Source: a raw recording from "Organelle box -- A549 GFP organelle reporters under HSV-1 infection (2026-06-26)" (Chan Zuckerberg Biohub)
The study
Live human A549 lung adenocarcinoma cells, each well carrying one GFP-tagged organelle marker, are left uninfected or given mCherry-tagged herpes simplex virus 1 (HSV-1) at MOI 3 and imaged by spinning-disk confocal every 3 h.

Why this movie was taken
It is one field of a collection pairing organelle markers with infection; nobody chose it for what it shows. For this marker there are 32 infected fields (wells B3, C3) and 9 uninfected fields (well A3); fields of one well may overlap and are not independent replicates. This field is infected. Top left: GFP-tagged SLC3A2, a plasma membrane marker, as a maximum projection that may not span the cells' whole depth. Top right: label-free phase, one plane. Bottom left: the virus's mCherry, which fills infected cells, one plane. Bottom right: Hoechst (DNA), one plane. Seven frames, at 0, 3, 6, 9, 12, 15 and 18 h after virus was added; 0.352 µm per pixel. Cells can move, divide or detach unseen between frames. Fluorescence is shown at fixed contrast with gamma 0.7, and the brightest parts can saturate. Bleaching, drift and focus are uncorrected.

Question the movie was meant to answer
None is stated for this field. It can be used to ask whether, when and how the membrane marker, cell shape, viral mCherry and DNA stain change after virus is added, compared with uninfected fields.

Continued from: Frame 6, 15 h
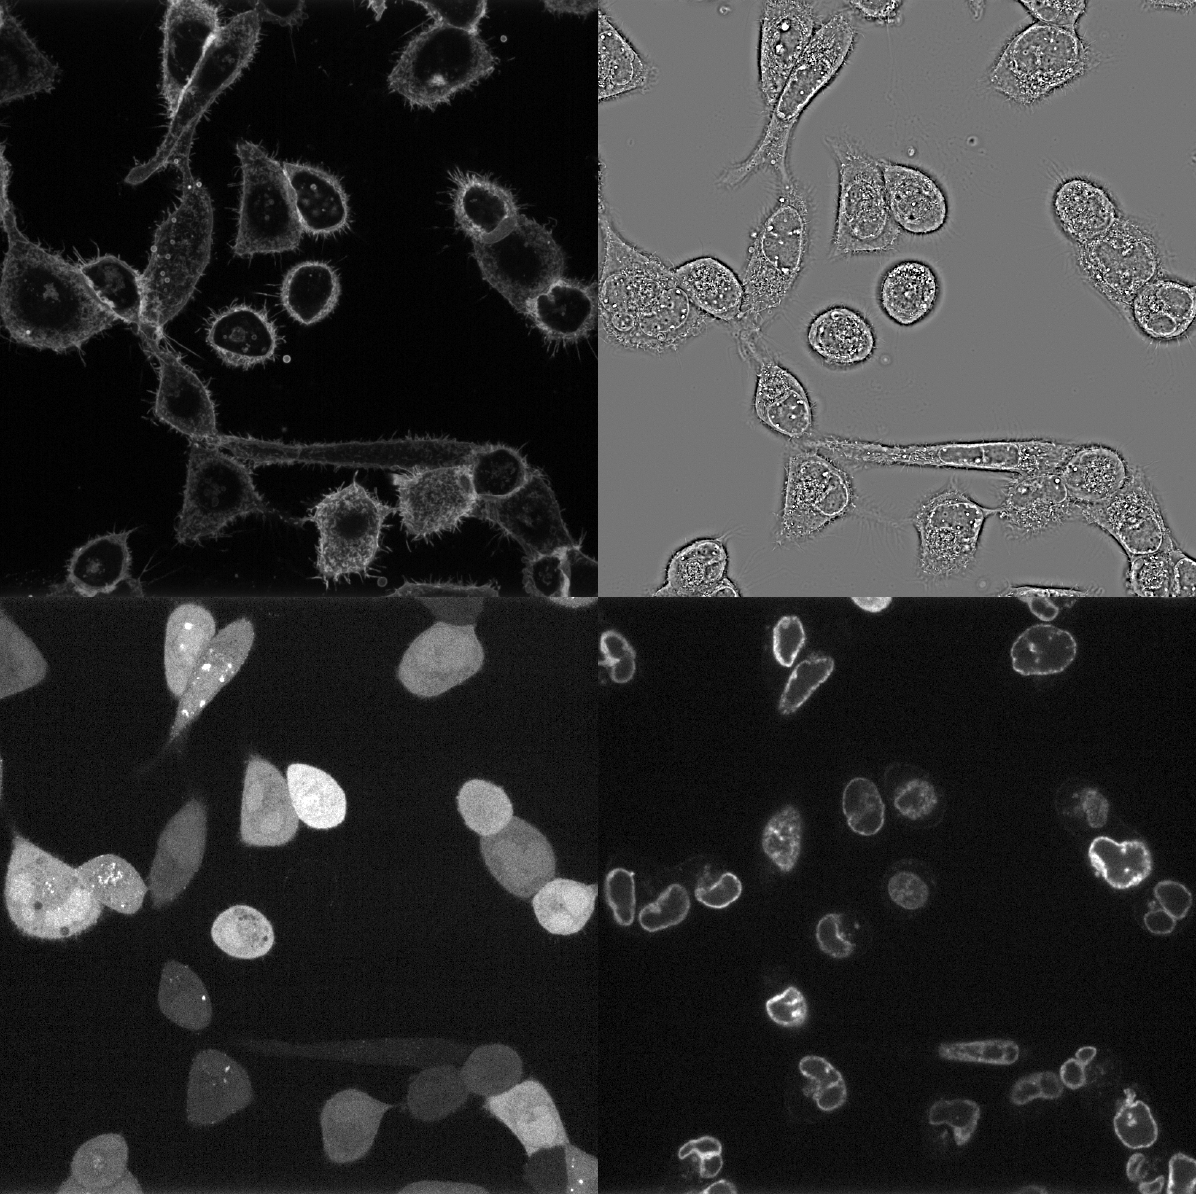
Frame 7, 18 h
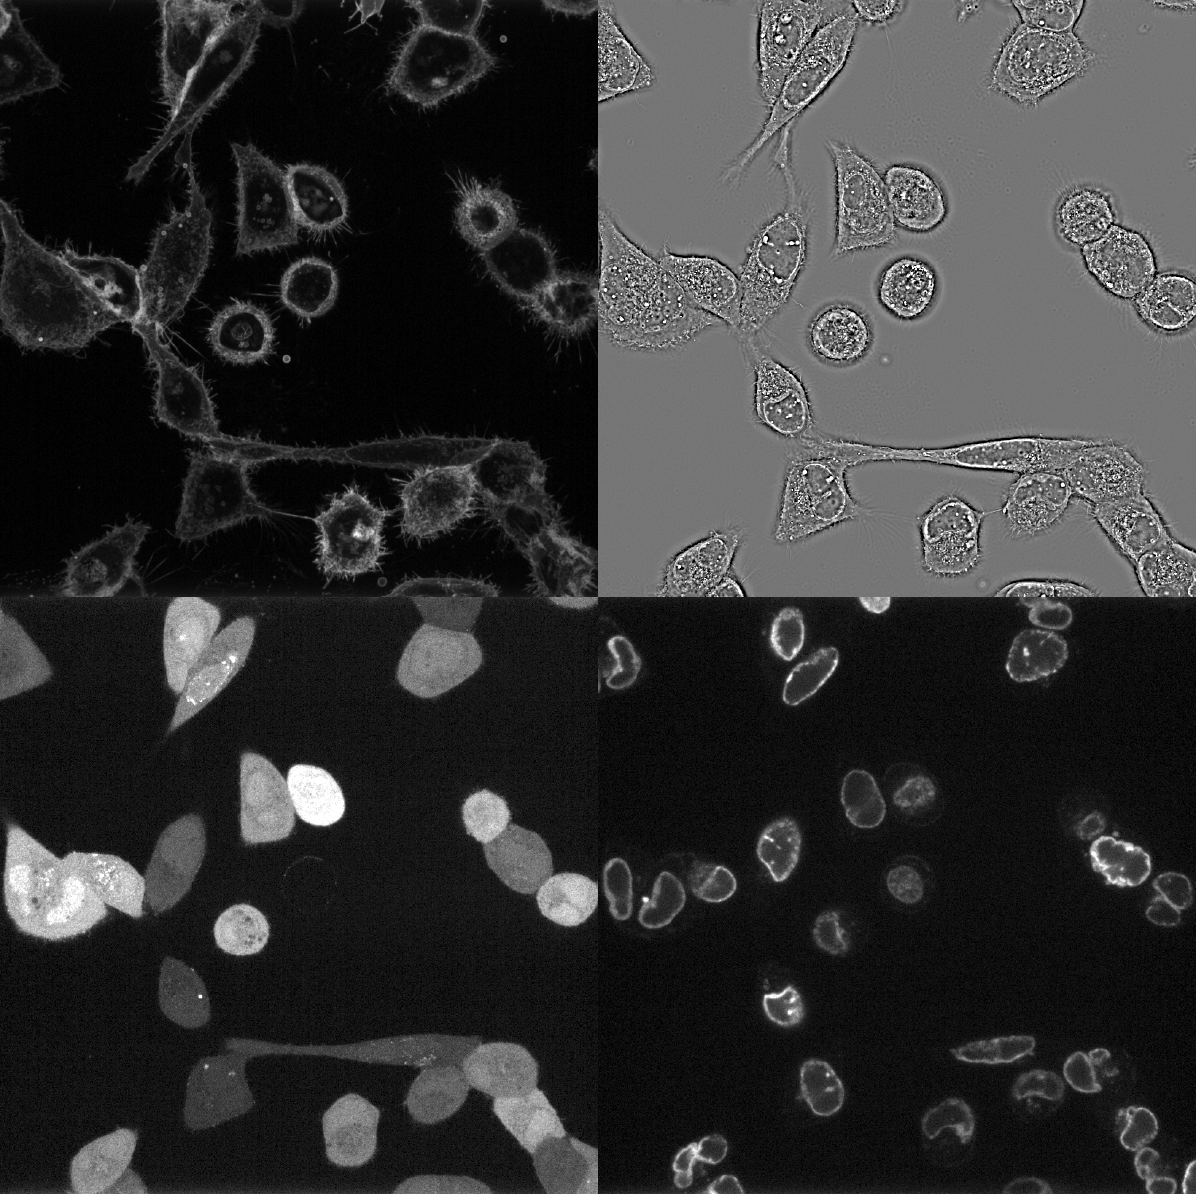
Viral expression is still climbing in the late cells, and internal compartments marked by mCherry and SLC3A2 are becoming conspicuous. The strap cell has brightened about fourfold and its lower-cluster neighbours two- to threefold. The strap cell's Hoechst is now a clear rim, and puncta have appeared near its nucleus. The two lower chain cells remain dim and almost unchanged.

The large chain cell keeps mCherry enriched in its two Hoechst-marked nuclei, probably through nuclear retention of a tagged viral product, with puncta between them that favour perinuclear aggregates or assembly sites. In the upper-chain cell, mCherry is now finer and lies along the inside of the nuclear rim. In the small chain cell, mCherry puncta lie near newly bright SLC3A2 bodies, and the spiky cell also shows a bright internal SLC3A2 mass. These may be secretory or endocytic membranes, but the spiky cell's upper surface hid its interior until now, and projection with single-plane images cannot prove overlap.

The central round cell still lacks internal mCherry, but the line along its edge is clearer. Its edge carried more SLC3A2 at 12 h without any mCherry, so bleed-through is unlikely and surface-bound viral material is the better guess.

The strap cell has narrowed to a waist, while a lower-edge cell has respread. SLC3A2 still encloses the cells, so expression is widespread without obvious lysis by 18 h.

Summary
SLC3A2 reports the A549 cell surface and its adhesions, mCherry reports viral gene expression, and Hoechst shows how the nucleus is reorganised. At 0 h most cells were flat and joined, with textured nuclei. By 3 h several had contracted while mCherry was still at background. By 6 h about seven cells clearly expressed mCherry and a few more were barely positive, the central island had broken up, and some nuclei had chromatin rims or crescents around dim interiors, probably because viral replication compartments displaced host DNA. Expression rose and reached more cells at 9 and 12 h, while several infected cells partly respread. mCherry specks, seen over or beside nuclei by 9 h, grew into bright bodies in some cells by 12 h, and nuclear enrichment followed. By 15 h nearly every cell was positive, including the strap cell, whose nucleus opened dim patches at 12 h and was a clear rim by 18 h. Internal SLC3A2 gathered into clusters in some infected cells from 6 h. One round cell, and one cell cut by the field's edge, still lacked internal mCherry at 18 h. Infected cells kept SLC3A2-marked borders with no obvious lysis, so viral expression and nuclear remodelling advanced well before any visible surface rupture.

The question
Largely answered for when and how; causes stay partly open. Viral mCherry is the clearest change: absent at 0 and 3 h, faint at 6 h, and brighter and more widespread from 9 to 18 h, with onset and rate differing between cells. Chromatin moves toward the nuclear edge from 6 h, sometimes when mCherry is barely or not yet measurable. Cell shape changes from 3 h, but rounding does not track expression: some positive cells respread and one negative cell rounds. Three uninfected fields show the contrast: no mCherry rise, no chromatin rims, dividing cells in at least one, and cell cover growing from about 60% to nearly 100% of the field, while here it shrinks from about 55% to 33%. Mean SLC3A2 signal within cells halves here and nearly halves in two other infected fields but holds roughly steady in the uninfected ones. Bleaching or focus alone is therefore unlikely, although altered cell height and reduced replacement of bleached protein prevent reading this as degradation. The shrinkage, chromatin change and SLC3A2 dimming thus go with the infected wells; the uninfected cells came from one well, so well differences are not excluded, and the cause of each single cell's rounding remains tentative.

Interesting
1. The central round cell contracted between 6 and 9 h yet kept granular, even chromatin and no internal mCherry through 18 h, when a thin mCherry line marked its edge. Bleed-through is unlikely, so it may have met viral material without expressing it: blocked early, infected late, or rounded for other reasons. Its negativity is fairly secure; the cause is not. Staining for incoming genomes and ICP4, with a viability dye, would separate these.

2. The two lower chain cells were barely positive at 6 h with clumped chromatin, rose steeply by 9 h, then nearly levelled off from 12 h, while the spiky cell, first positive at 12 h, overtook them about threefold by 18 h. Replication and late protein output may be uncoupled. I am confident of the difference, not the mechanism. Single-cell viral DNA and late-transcript imaging would test it.

3. Internal SLC3A2 was reorganised. In the upper-right cell scattered puncta gathered into a cluster at 6 h and condensed into bright bodies from 12 h; bright bodies were conspicuous in the small chain cell and the spiky cell by 18 h. They could be redirected secretory or endocytic membranes, perhaps used in viral envelopment; confidence in that role is low, partly because flat cells hide their interiors in projection. Surface-pulse labelling of SLC3A2 with z-stacks, Golgi and endosome markers and viral glycoproteins, beside uninfected controls, would test this.

